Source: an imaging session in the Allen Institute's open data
# One burst per trial, until one was not enough: a motor cortex neuron was asked for more than it gave

For five and a half minutes, a single neuron in the motor cortex of a thirsty mouse pulled a water spout to the animal's mouth almost every time it was asked, succeeding on 34 of 36 trials. Then the exchange rate between its activity and the spout's movement was cut for a second time, and it succeeded on 3 of the next 24. The neuron did not rise to the demand. It went on producing the bursts it had produced before the task began, at about the same size and in the company of the same neighbours.

The session therefore shows how far a circuit can get in a brain-computer interface with the activity it already has. One group of cells stirred when the spout slid away, ahead of the sound meant to start the trial. One cell followed the spout's approach, and another appeared to follow the mouse's attempts to drink. And a cell that had been almost silent throughout suddenly became active for one minute, then fell silent again.

## The circuit and the task

The cells lay 150 micrometres deep in primary motor cortex, in the upper part of layer 2/3. Neurons in this layer excite one another, receive input from sensory cortex and thalamus, and drive the deeper neurons that send commands out of the cortex. Twenty hand-picked cells were watched 58 times a second in a 15-week-old male mouse. Their calcium-dependent fluorescence, which rises when a neuron fires, is given here as a percentage above each cell's own baseline. The cells' types and the mouse's earlier training are not recorded, but after four weeks on restricted water it may already have known the task.

After 100 seconds of rest came 60 trials in about eleven minutes. One cell, the conditioned neuron, controlled a motorised spout. Whenever its brightness exceeded a fixed threshold, the spout advanced at a speed proportional to the excess, apart from occasional brief stalls in the link. After a start tone, the neuron had ten seconds to bring the spout 7 millimetres to the mouth, where a lick released water. Successful or not, the spout then stayed put for at least three seconds before sliding back for the next trial. After a success it also waited for the neuron to be quiet.

The gain, meaning the travel bought by a given amount of activity, was lowered twice. Thirteen easy trials were followed by 23 medium trials at 65% of the original gain, then 24 hard trials at 42%.

In published work on this task, mice learn within tens of trials. The conditioned neuron's activity roughly doubles by trial 40, while most neighbours change little (Daie and colleagues, 2026, bioRxiv preprint). This session went differently.

## The neuron succeeded with bursts it already had

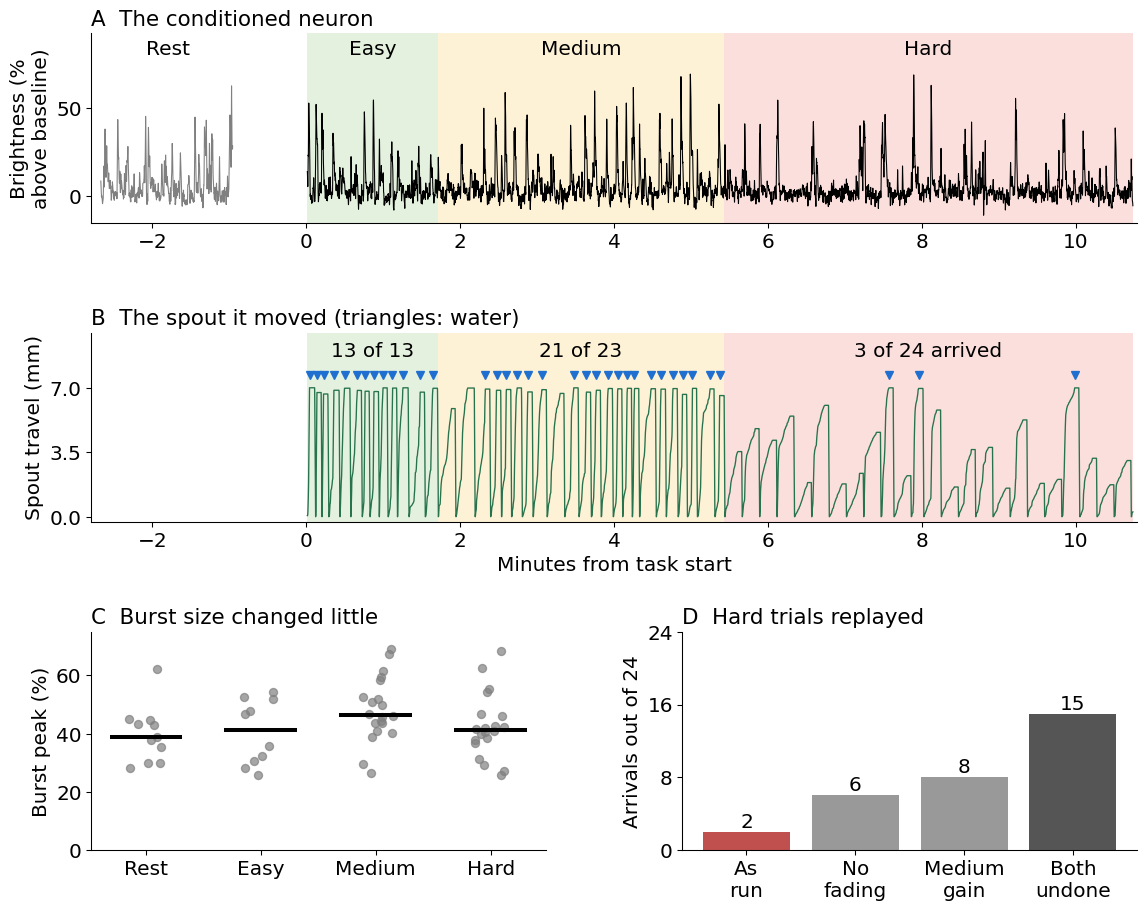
The conditioned neuron worked in isolated bursts lasting a second or two. Counting those that peaked more than 25% above baseline, it gave 6.5 a minute at rest, 5.9 during the easy trials, 5.4 during the medium ones and 3.8 during the hard ones. Their median heights were 39%, 41%, 46% and 41%. Bursts during the task were not reliably larger than bursts at rest, although those of the medium block came close (p = 0.05).

That was enough at first. Played through the same spout mechanism at the task's starting brightness, the neuron's resting activity would have completed 99% of ten-second stretches at the easy gain and 82% at the medium gain. The rest period was short, so these figures are rough, but the real success rates of 100% and 91% needed little or no learning that day.

There is some evidence on the other side. Within the medium block, the median time to bring in the spout fell from 6.7 seconds in the first half to 3.6 in the second (trend across trials, p = 0.03), although the easy trials before it had grown slower (p = 0.01). The neuron's peak per trial rose from 38% to 50% across the medium block, though less convincingly (p = 0.08). Sixteen of that block's 20 bursts began between 1.7 and 4.3 seconds after the tone. The mouse may have been settling into a routine just as the gain was cut again.

The bursts also respected the structure of the trial. None of the 50 began in the pauses after the spout had arrived, where chance would have placed about ten. Drinking may suppress the cell, but those pauses also tended to come just after a burst, and the cell seldom burst twice in quick succession even without reward. The simplest reading is that the events of each trial timed an existing burst, with at most a modest increase in its size.

## Lower gain and fading light undid the success

A typical burst was worth 8.7 millimetres of travel at the easy gain, 5.7 at the medium gain and 3.7 at the hard gain. At the hard gain, not one of the session's 50 bursts would have covered the distance in its first two seconds. A task that one burst could solve had become a task that usually needed two.

The spout also crept forward between bursts, because small fluctuations and measurement noise crossed the threshold and the electronics added a slight leak. This creep amounted to about 7.4 millimetres per ten seconds in easy trials, 4.6 in medium trials and 1.8 in hard ones. Five of the first 34 successes involved no full burst at all.

Lower gain was only part of that loss. The neuron's baseline fluorescence faded by 7% over the task, as did that of the typical neighbour, probably through bleaching or a slow optical change. The threshold stayed where it was, so the cell slipped steadily further beneath it.

Replaying the hard trials separates the causes. The replay tracks real spout travel closely (correlation 0.98) and gives 2 successes where there were really 3. Undoing the fading raises this to 6. Restoring the medium gain raises it to 8, and doing both raises it to 15 of 24. The nine that still fail are the nine hard trials with no full burst. The medium block had four such trials, a difference that could be chance.

Per trial, the neuron gave much what it had given before: 20 bursts in 23 medium trials, then 20 in 24 hard ones. Its average activity, allowing for fading, dropped from 7.3% to 5.1%, but that was nearly the same output spread over longer trials. It did not use the extra time to burst again.

Rewards fell from 5.4 a minute to 0.6. The neuron's resting activity would have met the hard demand in about half of ten-second stretches at its starting brightness, but in only one in eight after the fading. A plausible mechanism for the failure to adapt is that reinforcement needs successes to work on, and gain and fading together had made them rare. Five minutes may also simply have been too short.

## The burst belonged to a group that existed before the task

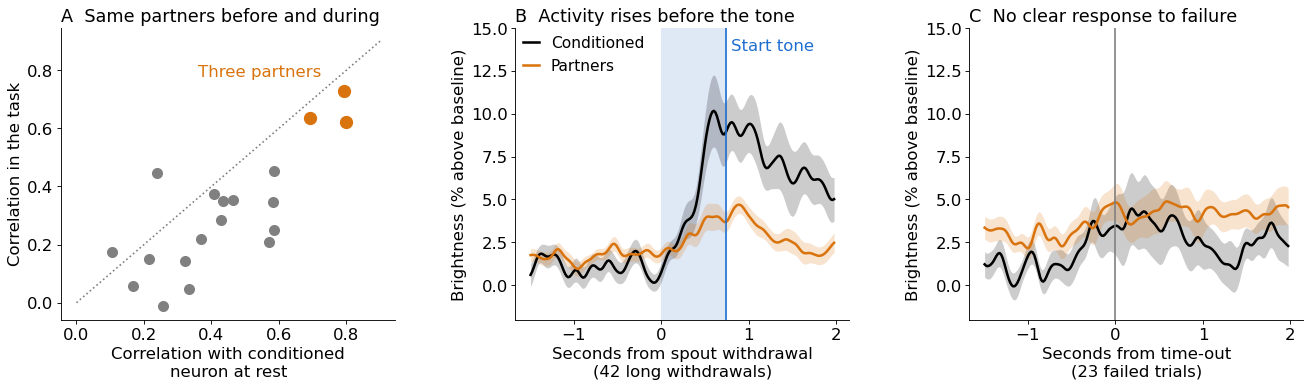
Only one neuron moved the spout, but it did not burst alone. Three partners followed it closely, with correlations of 0.62 to 0.73 during the task. The same three had been its closest partners at rest, at 0.69 to 0.80. Across all 19 neighbours, coupling at rest predicted coupling in the task (correlation 0.77). For 17 of them, the coupling was weaker during the task, as it was for three quarters of all pairs of cells.

A glow shared by the whole field does not explain the partnership, since correlations of about 0.4 to 0.65 remained after allowing for the other cells' common signal. The partners' frame-to-frame noise was independent of the conditioned neuron's, so they were not duplicate measurements of one spot. Without an image, a branch of the same neuron cannot be fully excluded.

The likely mechanism is common input, perhaps reinforced by local excitatory connections. Movements that nobody asked for are known to shape activity across much of the mouse brain (Wang and colleagues, 2025, Nature Neuroscience). My guess is that this group accompanies some habitual movement or shift of posture, and that the mouse earned its water by making it. Body movements were not available to test this.

## The departing spout roused the circuit, and failure did not

The conditioned neuron began to rise before the start tone. The preceding event was the spout's withdrawal, which began 0.3 to 0.8 seconds earlier. In the last quarter second before the tone, the neuron was brighter than before the withdrawal on 47 of 59 occasions, typically by 4 percentage points and on average by 9. Nine of its 50 bursts began during withdrawals, which took up only 6% of the task. Twelve of the 20 cells rose reliably within 0.7 seconds of the spout starting back, and none fell. That interval sometimes included the tone, but on the 42 longer withdrawals five cells had clearly risen before it sounded.

The conditioned neuron's response was about the same size in all three blocks, so it was not built up during the session. It also followed failures, when the spout left without waiting for the neuron to be quiet, and the brain was no more displaced then than at other quiet times. The sound of the motor or a brush against the whiskers probably triggers it, directly or by provoking a movement. Anticipation could contribute, because the pause was nearly constant in length.

The moment of failure, by contrast, left no clear trace. When the ten seconds expired, none of the 20 cells changed reliably across the 23 failed trials. Three seconds later on those same trials, 13 cells rose as the spout withdrew and the next trial began, so the circuit was still responsive. At time-out an already slow spout merely stopped, and the mouse may have had little way of noticing. These cells marked a physical event and gave no detectable sign of the missed deadline.

## One cell followed the spout's approach

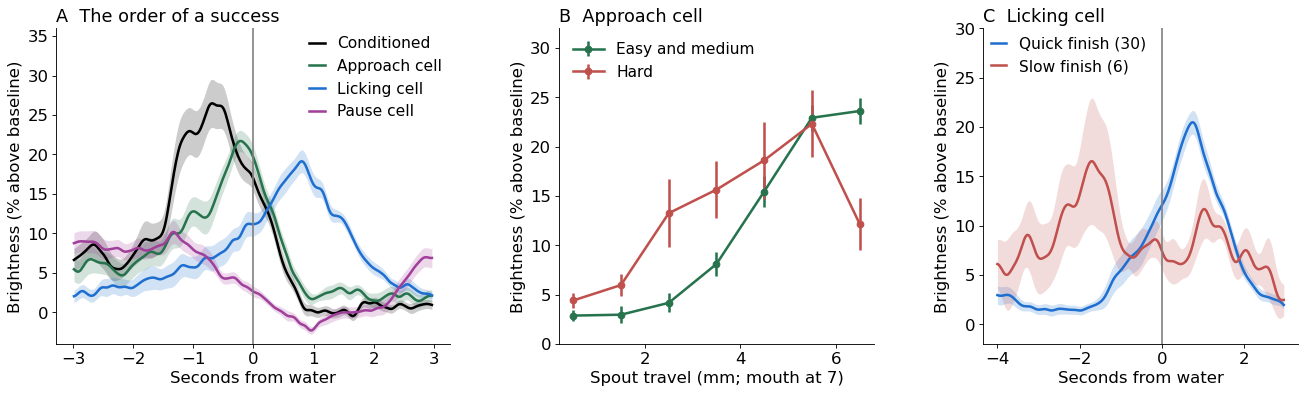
Success unfolded in a consistent order. On average the conditioned neuron peaked 0.6 seconds before water, an "approach cell" 0.2 seconds before, and a "licking cell" 0.8 seconds after. These three kept that order on 31 of 36 rewarded trials, although the task itself puts the conditioned neuron ahead of the water. Seventeen of the 20 cells changed reliably around reward, and their order of peaking was similar in alternate trials (rank correlation 0.84).

The approach cell grew brighter as the spout came closer, from 3 or 4% at the far end to about 22% with 1 to 2 millimetres to go. It did so in hard trials too, although there it rose earlier along the path and fell off over the last millimetre.

Since the conditioned neuron moved the spout, the approach cell might merely have been echoing it. Two observations argue otherwise. The conditioned neuron's recent activity and the time in the trial predicted 33% of the approach cell's variation on held-out trials, and adding spout position raised this to 53%. Failed trials also left the spout parked at different distances. With it parked more than 4 millimetres along, the cell averaged 11%. With it parked less than 3 millimetres along, the cell averaged 3% (nine trials each; relation to distance across all failures, p = 0.03).

Yet this was no simple distance gauge. After water arrived, the cell fell to 2% with the spout still at the mouth. Water was not needed to quieten it. On eight occasions the mouse licked a dry spout for about one to two seconds, and the cell fell on all eight, on average from 23% just before the first lick to 10%. It was most active when the spout was near and licking had not yet begun. Preparation to lick would fit, and so would input from whiskers, which a pole on the spout is meant to touch in the published task. The consequences of one neuron's burst may thus have come back, by way of the outside world, to another cell in the same patch of cortex.

## An apparent reward cell peaked before the reward on slow trials

Averaged over all successes, the licking cell looks like a detector of water. Slow trials argue that it is not. On six rewarded trials, the spout took more than two seconds to cover its last 1.5 millimetres, and the mouse began licking 0.5 to 1.9 seconds before water came. On five of these the cell's highest peak of the trial came before the water, and the median peak across the six was 2.0 seconds early. Its activity after water was then only 8%, against 18% on the 30 quick finishes (p < 0.001). It also reached 14% during two long bouts of licking that yielded nothing.

The cell probably follows the start of a licking effort, including tongue movements towards a spout still out of reach, which the contact sensor would miss. A "pause cell" did the reverse. It was busy through most of the trial and dropped by 9 percentage points during drinking. The two were opposed during the task (correlation −0.47) and already at rest (−0.35), as expected if separate populations serve mouth movements and some competing state.

Tissue movement is a real rival here. The brain sat about 7 micrometres from its usual position during drinking, against 2 otherwise. Displacement accounted for 29% of the licking cell's variation and 12% of the pause cell's, compared with 1% for the conditioned neuron and 4% for the approach cell. On about a third of 83 large displacements the licking cell stayed near baseline, so movement alone does not reliably produce its signal, but it may contribute.

## One cell returned to its resting habits when the water stopped

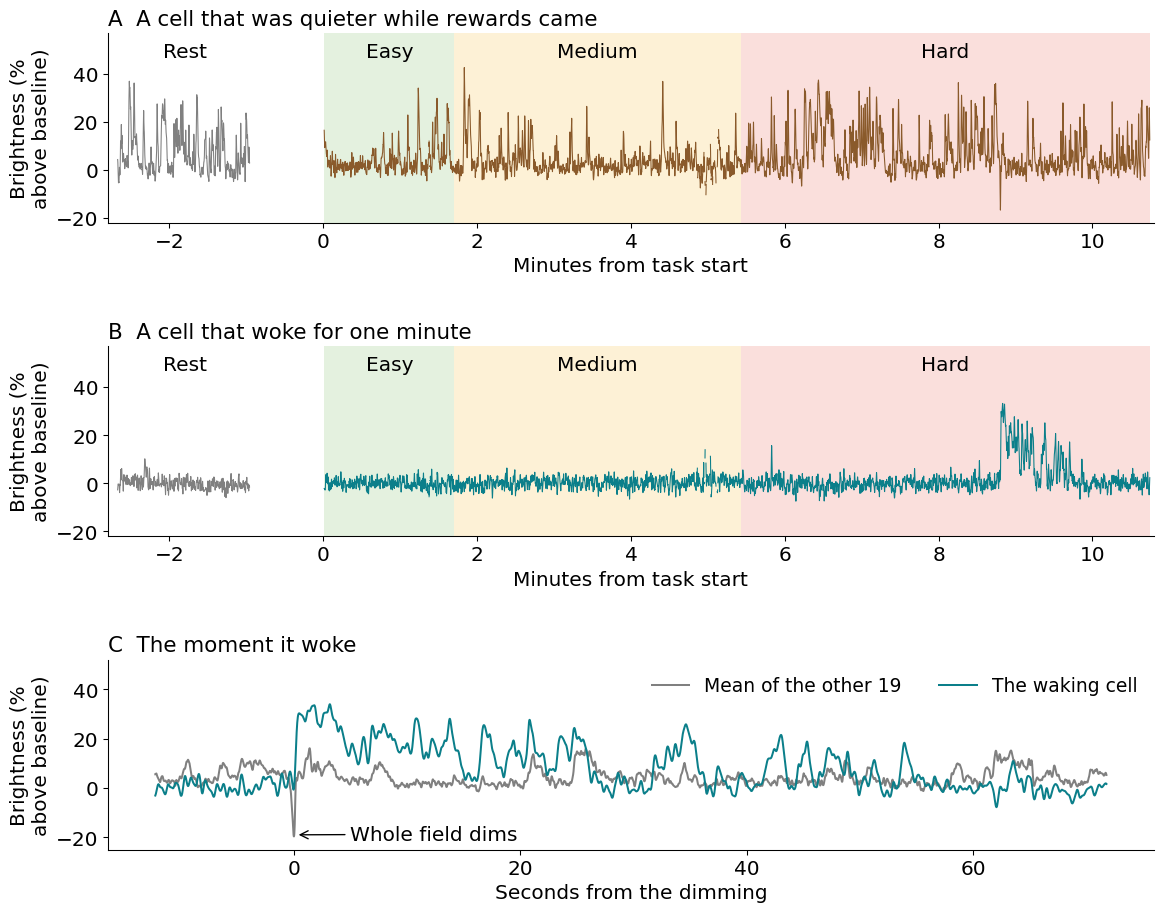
One neighbour gave 14 calcium transients a minute at rest. It dropped to 5.9 a minute in the easy block, stayed at 5.9 in the medium block, and climbed back to 13 in the hard block. Less time spent drinking does not explain the rebound. Even during trials with the spout still far away, its rate doubled, from 7.5 to 15 a minute.

The wider circuit moved the same way. The pattern of correlations among all pairs of cells in the hard block resembled the pattern at rest (similarity 0.85) more than the well-rewarded blocks did (0.63). The difference remained when periods of licking were left out.

My guess is that the mouse was slipping out of an engaged state, and that this cell is held down during engagement by inhibition or a neuromodulator. The evidence is suggestive only. The cell was singled out after the fact, the one transition into failure cannot be separated from passing time or waning thirst, and its rise in average brightness is not clearly beyond slow chance fluctuation (p = 0.07).

## A nearly silent cell woke for a minute

Three cells changed by no more than about one percentage point around withdrawal, reward or time-out. One of them produced the session's strangest event. It had shown no transient at rest and just one clear transient in almost nine minutes of the task.

Then, midway through a failed trial, the whole field dimmed at once, by about 21% on average for a third of a second. No other field-wide dip exceeded 5%. When the light returned, the quiet cell was 30% above its baseline. It stayed high for several seconds, then broke into separate transients that grew weaker, with 16 peaks in 54 seconds. Afterwards it settled at its old baseline and stayed there.

Many neighbours brightened briefly too, but none stayed up in this way. A lasting shift of focus fits poorly, because the other cells recovered and this one kept returning towards baseline between its later peaks, largely independently of the field (correlation 0.2).

The dimming looks like a jolt that briefly threw the tissue out of focus, although brain position was sampled too sparsely to confirm that, and something may instead have blocked the light. The licking cell stood at 29% just beforehand, with the spout still far away, which hints that the mouse was moving. In culture, deforming a cortical neuron with a pipette evokes calcium plateaus lasting about 40 seconds (Cepkenovic and colleagues, 2023, Scientific Reports). A jolt may have mechanically excited this cell, or the cell may have answered a startle or discomfort that nothing else in the session produced. One event cannot decide between these. It does show that a cell can be nearly silent for ten minutes and still be capable of a sustained calcium signal.

## What the session adds up to

These are twenty chosen cells in one mouse, and their signals include some light from surrounding tissue, so the fractions are not a census of motor cortex. Within those limits, the interface tapped a burst that a small group of cells already made, and other cells followed its consequences as the spout approached and the mouse drank. High success did not show that the neuron had learned, and the later failure was in good part a matter of gain and fading light. Across both, the burst itself changed remarkably little.

